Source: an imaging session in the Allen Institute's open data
# A still picture in a restless cortex: fidgets and 4 Hz pulses in the visual cortex of a novice mouse

For an hour this mouse faced stripes that stood still for seconds at a time. It had not learned its task, and it never ran. Its primary visual cortex (V1) was busy all the same. Each pattern switched on its own group of neurons, which stayed on for as long as the pattern did. Every few seconds the mouse fidgeted, rocking its running wheel by about 6 mm, and the signal in that group nearly doubled. Between these fidgets the activity sagged, and sometimes it broke into pulses, nearly four a second, that ran through every depth recorded.

The two kinds of event treated the picture differently. A fidget lifted most cells, but gave much the largest rise to those that represented what was on the screen. A pulse recruited those cells and, almost as strongly, the cells that preferred the same stripes with black and white exchanged.

## The circuit and the experiment

Signals from the eye reach V1 through the thalamus. They arrive mainly in layer 4 and spread to layers 2/3 above and layer 5 below. Layer 1, at the surface, contains only scattered inhibitory neurons, among axons from distant regions. Many V1 cells prefer one orientation of edge. "Simple" cells also need the light and dark regions to fall in particular places, whereas "complex" cells do not.

The mouse, a male of 103 days, made the calcium indicator jGCaMP8s in excitatory and inhibitory neurons alike, tethered to ribosomes so that it stays in cell bodies. A two-photon microscope followed 2,612 neurons in a column 400 µm wide, at eight depths from 48 to 314 µm, each 9.5 times a second. Activity is given as ΔF/F, the percentage rise in fluorescence over baseline, and changes in it as points.

The session belongs to the first stage of a change-detection task in which the mouse must earn its water (Groblewski et al., 2020, Frontiers in Behavioral Neuroscience). A static grating stayed on for a median of 8.6 s and then turned through a right angle, with no blank in between. This happened 345 times, and a lick within a second earned a drop. The four gratings are labelled 0°, 90°, 180° and 270°. Those 180° apart are called twins here. They share an orientation and, going by the published design, have black and white exchanged.

The mouse licked in time after 20 of 314 test changes (6.4%) and after 3 of 55 sham changes (5.5%), which is chance performance. It did collect 28 of the 31 free drops given at the remaining changes. Its net travel over the hour was 18 cm.

## Two orientations, four groups of cells

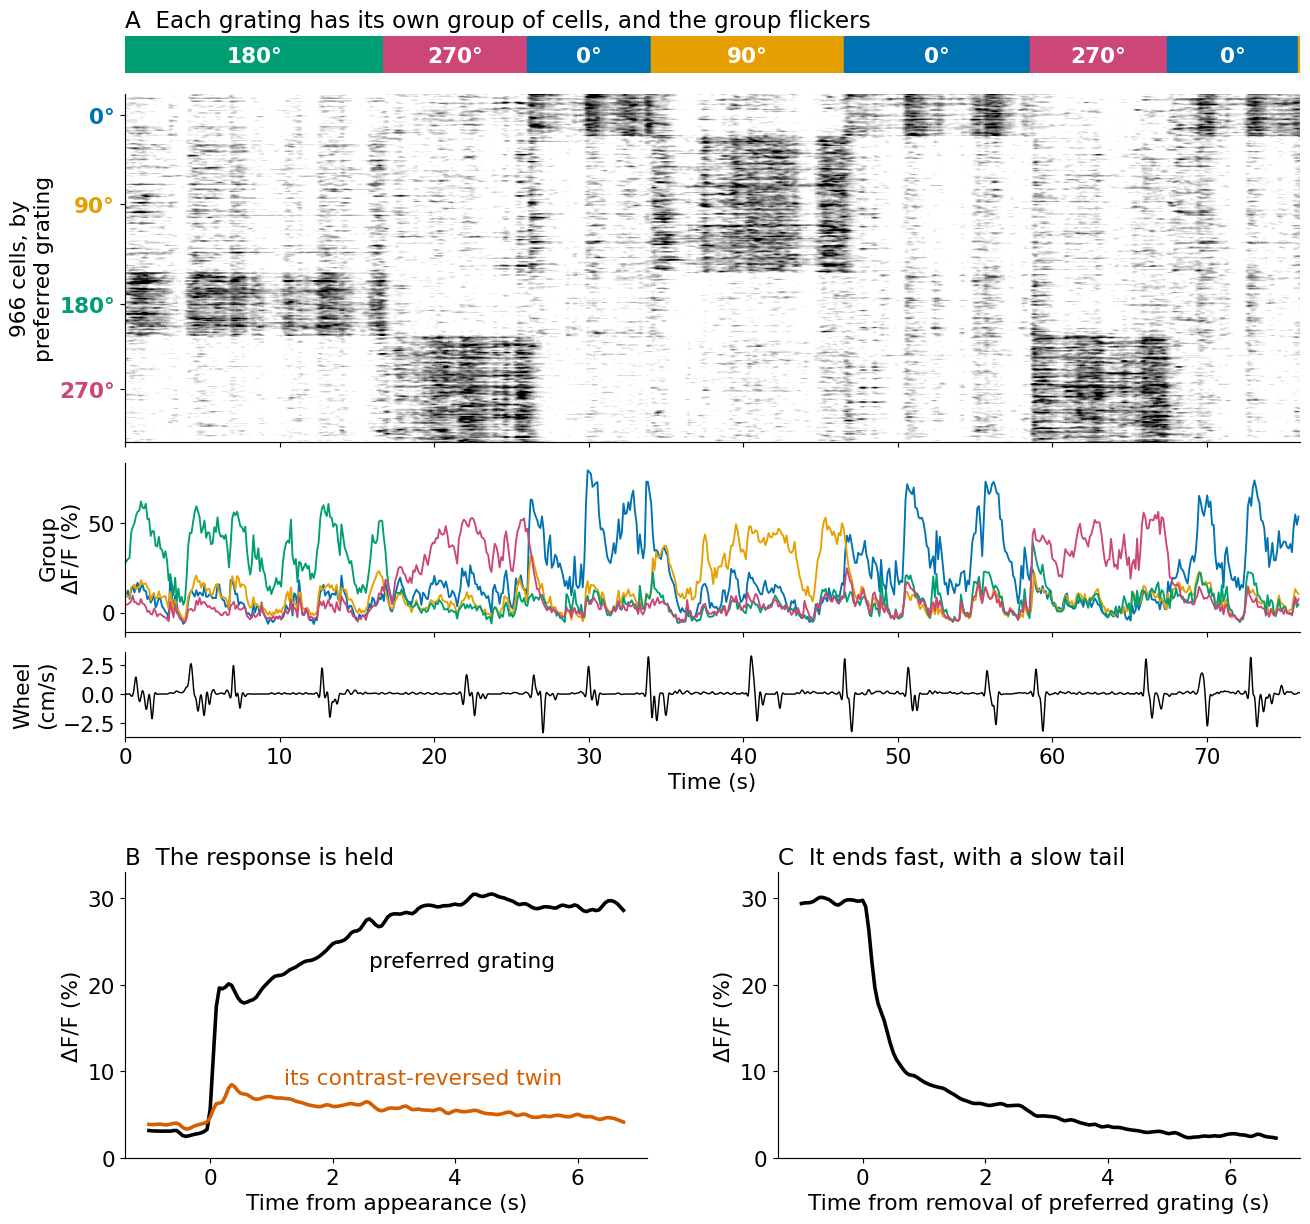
The task involves only two orientations, but the cortex treated the gratings as four different things (panel A). In 966 cells, 37% of the total, the identity of the grating explained more than a fifth of the trial-to-trial variation in activity 2 to 7 s after a change. No cell reached that level when the gratings were shuffled. These "holding" cells formed four groups, with 118 preferring 0°, 377 preferring 90°, 176 preferring 180° and 295 preferring 270°. Weaker preferences were common, with 82% of all cells passing a criterion of one twentieth.

For most holding cells, the twin of the preferred grating was hardly better than the wrong orientation. On trials not used to choose them, they averaged 29% ΔF/F for their own grating, 5.3% for its twin and 4.5% for the other two. Only 13% responded to the twin even half as well as to their favourite. The groups were intermingled in the tissue, and 92% of their members kept the same preference in both halves of the hour.

This is how simple cells behave, and the probable cause is that each cell's light-preferring and dark-preferring inputs line up with the bars of just one grating. It also suggests that the eye held, or kept returning to, much the same position for an hour. Any downstream neuron that needs orientation alone would have to pool two largely separate groups.

## The groups do not tire

Sensory responses commonly fade under a constant stimulus. The holding cells instead jumped to 20% ΔF/F within 0.3 s and then climbed to 29% by 4 s (panel B above). During the 53 gratings that lasted over 15 s, they stood at 28% after 4 to 7 s and 31% after 12 to 15 s. They did not need movement to stay on: on 34 trials with a motionless wheel they also reached 29%.

Holding cells are defined by their late activity, so they give a one-sided view. Among all 1,718 responsive cells, 34% grew stronger between the first half second and the later seconds, and 23% faded. Fading was the commoner course at 124 µm (31% of cells, against 20% growing), and growth was commoner at 236 µm (48%, against 16% fading). Cells picked for a brisk onset peaked at 37% ΔF/F and settled at 24%.

Much of the climb may be calcium accumulating, with no rise in firing. When the preferred grating vanished, the signal halved in about 0.3 s but left a tail lasting several seconds (panel C). A tail of that size, acting on steady firing, would produce about two thirds of the climb after the first second. The firm result is that the cells stay on. Their quick drop at the change suggests that they depend on continuing input from the eye.

## A fidget amplifies the picture on the screen

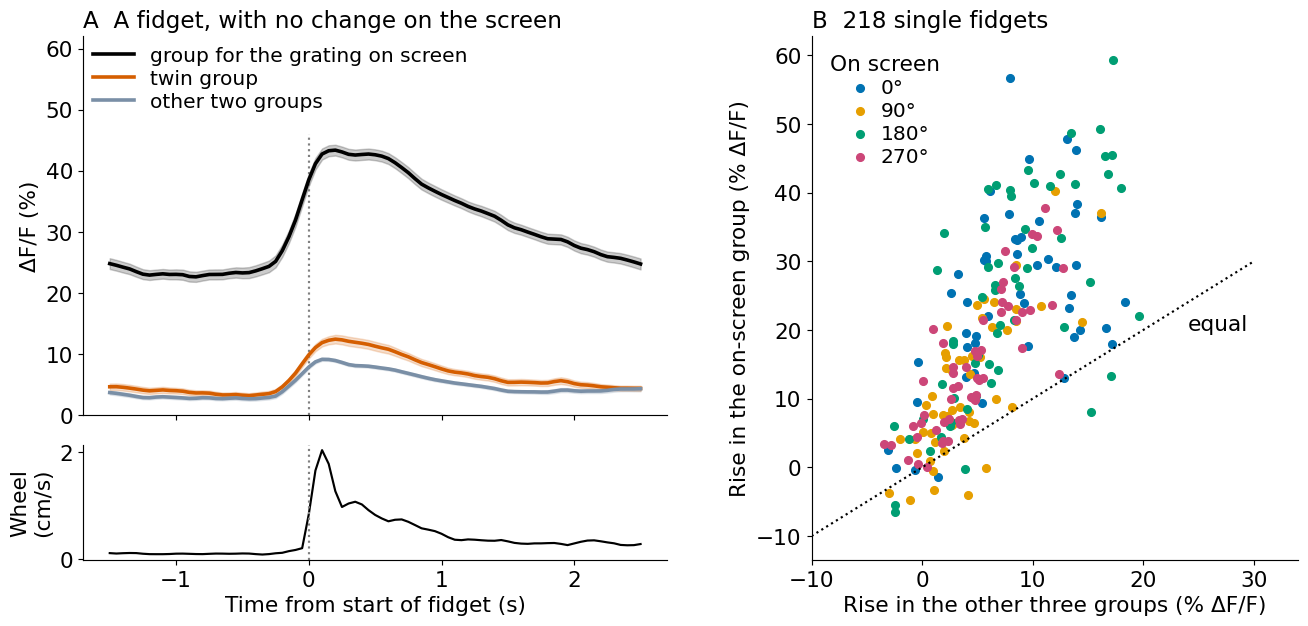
The mouse made 487 brief movements out of stillness, a median of 5.6 s apart. Of these, 218 fell well clear of any grating change or lick. After them, 75% of all cells rose and 2% fell. Averaged over the whole column, a fidget raised the signal by 5.7 points. A change of grating, which turns one group off as it turns another on, raised it by only about 3.

Cell for cell, the rise was largest in the group whose grating was showing (panel A). That group rose from 23% to 42% ΔF/F, a gain of 19 points, while its twin group gained 8 and the other two gained 5. The on-screen group gained more than the average of the others in 94% of single fidgets (panel B). Its boost came on top of a general lift: with 9% of the cells it took a quarter of the column's extra signal, and the other groups roughly tripled from their low starting levels. The rise was half complete about 80 ms before the wheel began to turn, though the body may stir before the wheel does, and half gone 1.3 s after. Stretches of continued stillness produced no rise.

Movement of the brain under the microscope is a poor explanation. Almost no cells dimmed, and a given cell's gain depended on the grating. The same pattern appeared with or without subtraction of the surrounding glow. Licking in the absence of any change, which nearly always came with wheel movement, likewise lifted the on-screen group from 25% to 42%.

Running is well known to amplify visual responses in mouse V1. In contrast, a large survey of startle-like fidgets found that they raised or lowered the activity of up to 47% of excitatory cells without interacting with responses to drifting gratings (Ramadan et al., 2022, eNeuro). Here the interaction is strong, although these gratings were static and the movements may not be of the same kind.

Two mechanisms could produce it. A brief surge of arousal could raise the gain of thalamus and cortex. Alternatively, the eyes could move with the body and refresh the image on the retina. In head-fixed mice, rapid eye movements are mostly horizontal and accompany attempted head turns (Zahler et al., 2021, eLife). A horizontal shift should matter most for vertical bars. The gain was indeed about 25 points for the 0° and 180° gratings, presumed vertical, and 12 to 15 points for the other pair. The twin group, too, clearly outgained the remaining groups only with the vertical gratings. My guess is that both mechanisms contribute, but no eye record was available to separate them.

More movement did not always mean more activity. During some 50 s of almost unbroken rocking, late in the session, the on-screen group averaged only 23%. The gain per fidget also shrank, from 25 points in the first third of the hour to 14 in the last.

## In stillness the column pulses, and the twin group joins in

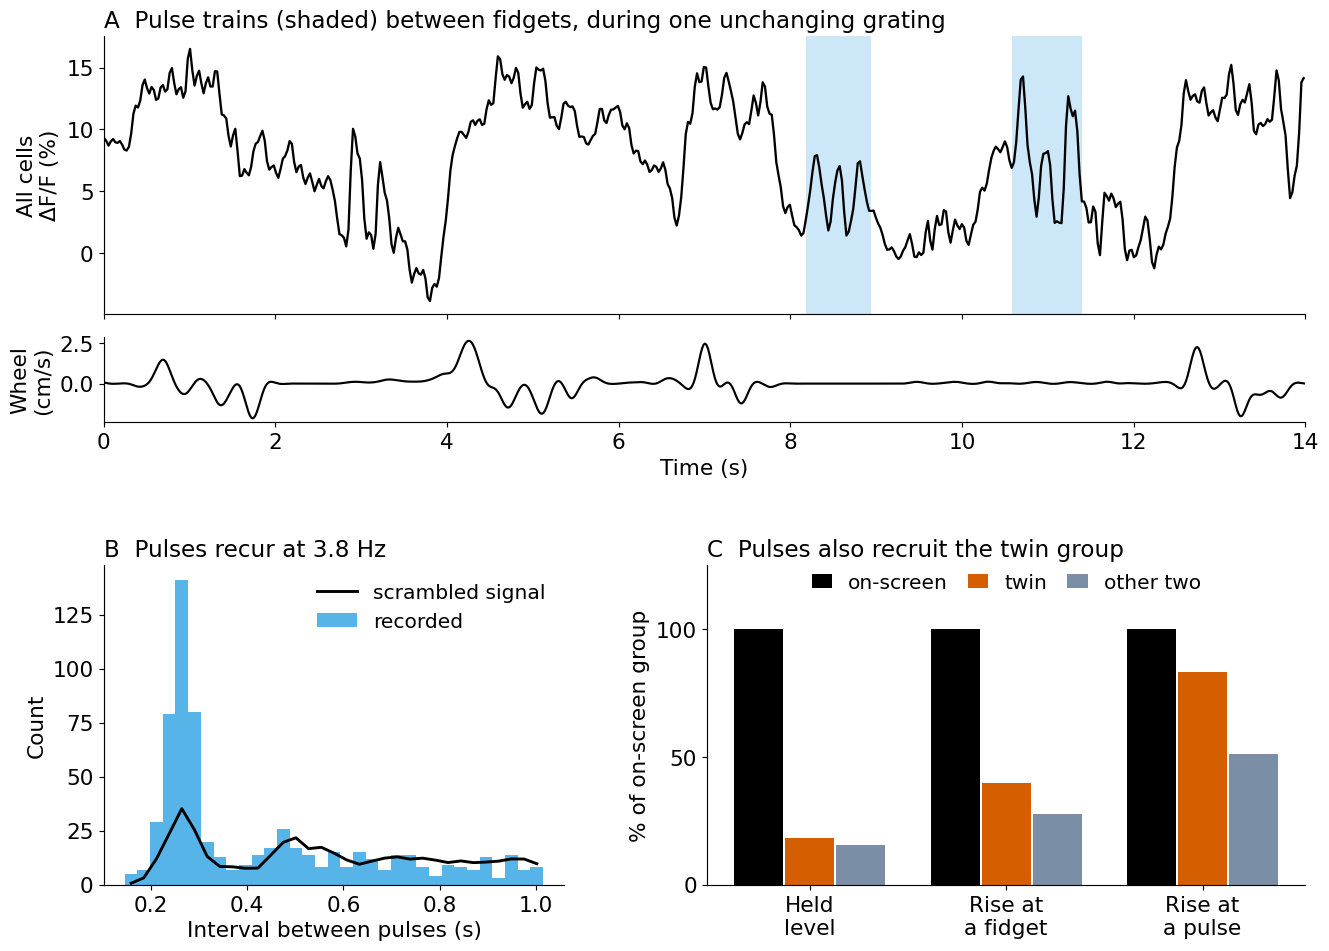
When the wheel was still, the column sometimes broke into sharp pulses about 265 ms apart, a rhythm of 3.8 Hz (panels A and B). There were 100 trains of three to six large pulses, against an average of 13 in scrambled signals with the same frequency content. The count depends on how large a pulse must be, and with a lenient threshold the excess disappears, but the frequency stayed at 3.7 to 3.8 Hz throughout.

The trains filled 3.7% of still time and 0.14% of moving time. They began a median of 2.1 s after the last movement and were not tied to grating changes, with only 12 starting in the second after one. Sixty-one came in the first 20 minutes. They marked a fall in the held signal, from 33% ΔF/F shortly before a train to 20% just after it.

The pulses brightened 55% of cells, ranging from 20% at 85 µm to 91% at 314 µm. Glow from neighbouring cells may inflate these fractions. Breathing can move the brain at a similar rate, but it should dim some cells as it brightens others. No cell was reliably dimmed, and the size of each cell's pulse depended on the grating.

That dependence was the surprise of the session (panel C). A pulse added 7.9 points to the on-screen group, 6.6 to its twin group and 4.1 to the groups for the other orientation. The twin group, nearly silent during steady viewing, thus received 83% as much as the correct group, compared with 40% at a fidget. Its advantage over the other orientation held for all four groups and was highly reliable across 77 trains (p < 0.001), although it nearly vanished in the two fifths of holding cells that were quietest under their twin grating. The activity added by a pulse thus favoured the orientation of the stripes but largely ignored which bars were light and which were dark. The held signal beneath it still told them apart, leaving the on-screen group about twice as high as its twin at the top of a pulse.

Electrical recordings have described a 3 to 5 Hz rhythm in awake mouse V1 that reduces visual responsiveness (Einstein et al., 2017, Journal of Neuroscience) and is tied to the visual thalamus (Nestvogel and McCormick, 2022, Neuron). These pulses are probably the same rhythm. Some indicator-expressing mouse lines also have abnormal synchronous discharges, but those usually spare visual cortex (Steinmetz et al., 2017, eNeuro).

Why the pulses reach the twin group is a matter for guesswork. Thalamic cells fire rebound bursts after being inhibited, so those held down by the current bars might burst and deliver something like a photographic negative. Alternatively, cortical cells of like orientation might excite one another whatever bar position they prefer. Saturation of the indicator in the already active group could also exaggerate the likeness between the two groups.

## Responses start at middle depths, and a few cells signal any change

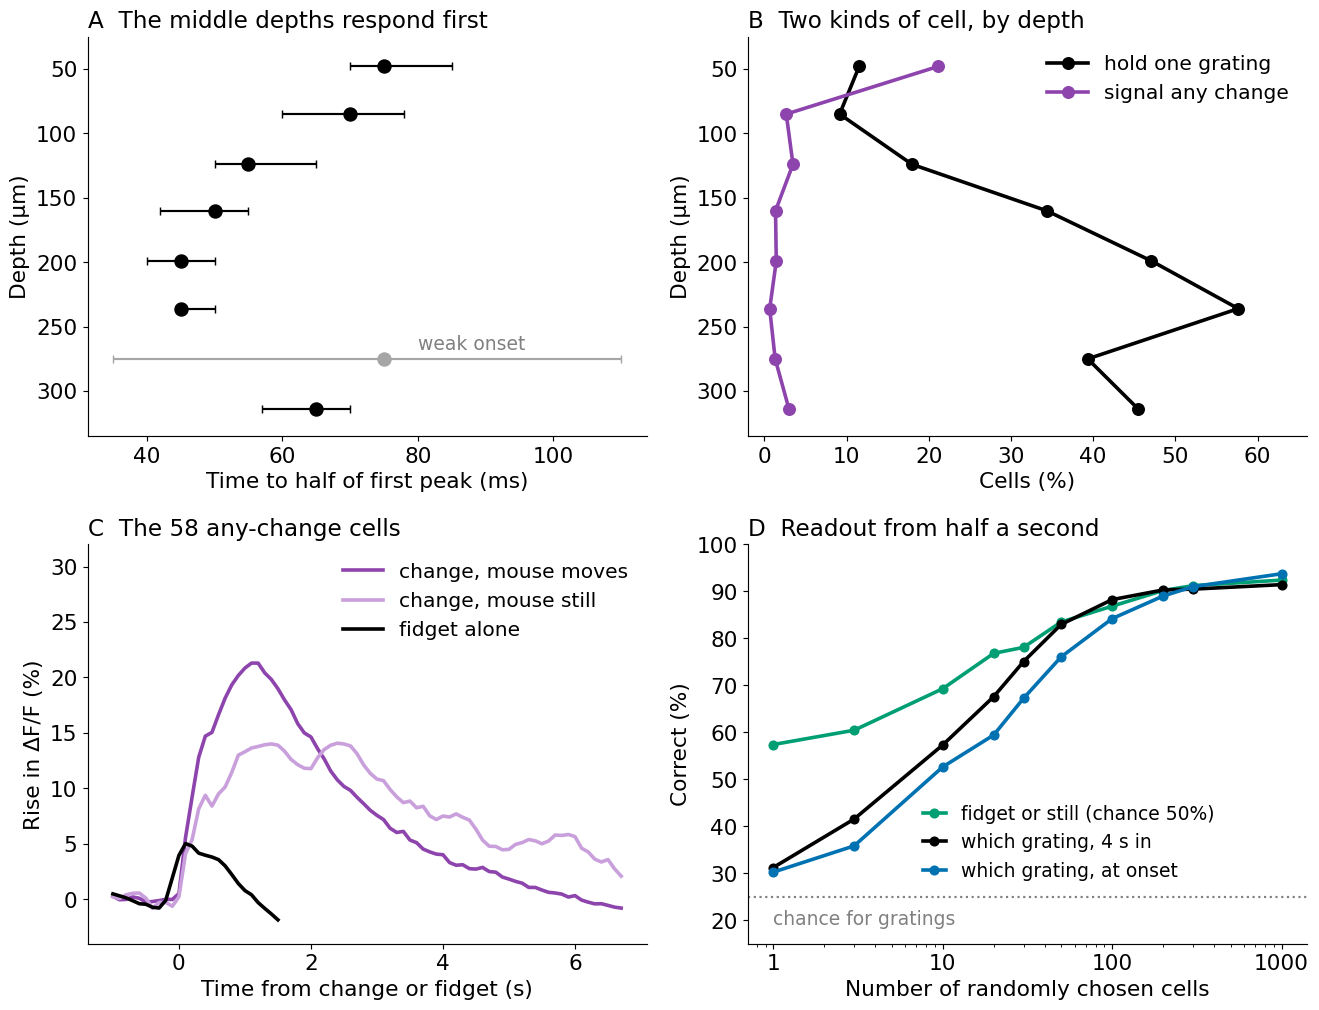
After a change, the cells at 199 and 236 µm reached half of their first peak in about 45 ms (panel A). Those at 124 µm took 55 ms, those at 48 µm took 75 ms and those at 314 µm took 65 ms. The average onset at 275 µm was too weak to time. These are averages over hundreds of changes, each uncertain by about 10 ms.

Holding cells were commonest where the response began. They made up 9% of cells at 85 µm, 34% at 160 µm, 58% at 236 µm and 45% at 314 µm (panel B). The gradient persisted among cells with similar recording noise. The share of responsive cells is known to nearly double from layer 2 to layer 4 (O'Herron et al., 2020, eNeuro). Clear onset responses did the same here, from 22% of cells at 85 µm to 41% at 236 µm, whereas holding became six times as common. The plane at 236 µm also had the smallest cell bodies and the largest onset. It behaves like the zone that receives thalamic input, although it is shallower than layer 4 is usually placed and the layers were not confirmed anatomically.

A different and much rarer kind of cell rose after a change to any of the four gratings. There were 58 of these, comprising 11 of the 52 cells at 48 µm (21%) and 1.8% of the cells below. Their response was prompt but long-lasting, half risen in about a quarter of a second, peaking after about 1.1 s and falling to half by about 3 s (panel C). They responded without reward or licking, gaining 12 points when the mouse stayed still and 18 when it moved. A fidget alone gave them only a brief 5 points.

Those at 48 µm, where cell bodies are sparse, probably lie in layer 1 and so are presumably inhibitory. They may pool many local inputs, or receive an alerting signal from elsewhere. Whatever its source, a general signal that something has changed is present in V1 while the mouse still makes no use of it.

## Most suppression is the loss of a preferred picture

On average, 458 cells (18%) fell after a change, with the largest share, 31%, at 236 µm. This looks like widespread inhibition, but it is mostly withdrawal of drive. These cells dropped by 21 points when their preferred grating had just been removed, and by only 2 points at changes that did not involve it. Only 21 cells fell at the arrival of each of the four gratings.

The arrival of the twin grating lowered 15% of holding cells at 236 and 275 µm, but at most 3% of those at 160 µm and above. This resembles the push-pull arrangement of simple cells, in which reversed contrast inhibits what the preferred contrast excites. Yet these deeper cells, too, had been partly driven by the outgoing grating. They stood at 13% ΔF/F beforehand, against 4% for the other holding cells at those depths, and fell only to 4%. Loss of drive could explain this, and with no blank screen between gratings there is no resting level against which to show inhibition.

## A hundred cells name the grating that the mouse ignores

From half a second of activity after a change, 10 randomly chosen cells identified the grating on 53% of held-out trials. Thirty cells reached 67%, a hundred reached 84% and the whole population reached 94% (panel D above). Blind guessing gives 25%, but the two orientations always alternated, so a hundred cells could score 51% even before the change. Four seconds after it, with the old response largely gone, a hundred cells gave 88%. The body could be read too: 20 cells told a fidget from stillness 77% of the time and a hundred cells 87%, against 50% by chance.

The state of the column mattered most to small sets of cells. In a single imaging frame, a hundred cells were right 89% of the time during fidgets and 74% during the quietest tenth of moments. The whole population still managed 90% in those lulls, perhaps helped by lingering calcium.

The whole population's errors at onset were all of one kind. All 22 confused 0° with 180°, while 90° and 270° were never confused. That is expected if the eye occasionally drifts sideways across vertical bars. The change itself was rarely in doubt. The shift in the population's activity revealed 283 of the 294 changes that the mouse missed, and gave a false alarm at only 1% of comparison moments without a change.

Onset responses were 35% larger on the 20 rewarded licks than on misses, which might suggest attention. But the wheel was moving on 15 of those 20 trials. Against misses that also involved movement, the difference fell to 16% and was no longer reliable (p = 0.09). Nothing here suggests that the mouse failed for lack of visual information in V1.

## What this session adds

In this one mouse, on one day, the stripes determined which cells were most active, and how active they were varied strongly with the animal's moment-to-moment state. In an animal that would be classed as stationary for the entire hour, the visual cortex swung every few seconds between an amplified state and a subdued, sometimes rhythmic one. Whether the fidgets work through the eyes or through arousal remains open, as does whether the pulses persist once the mouse starts to use what it sees.

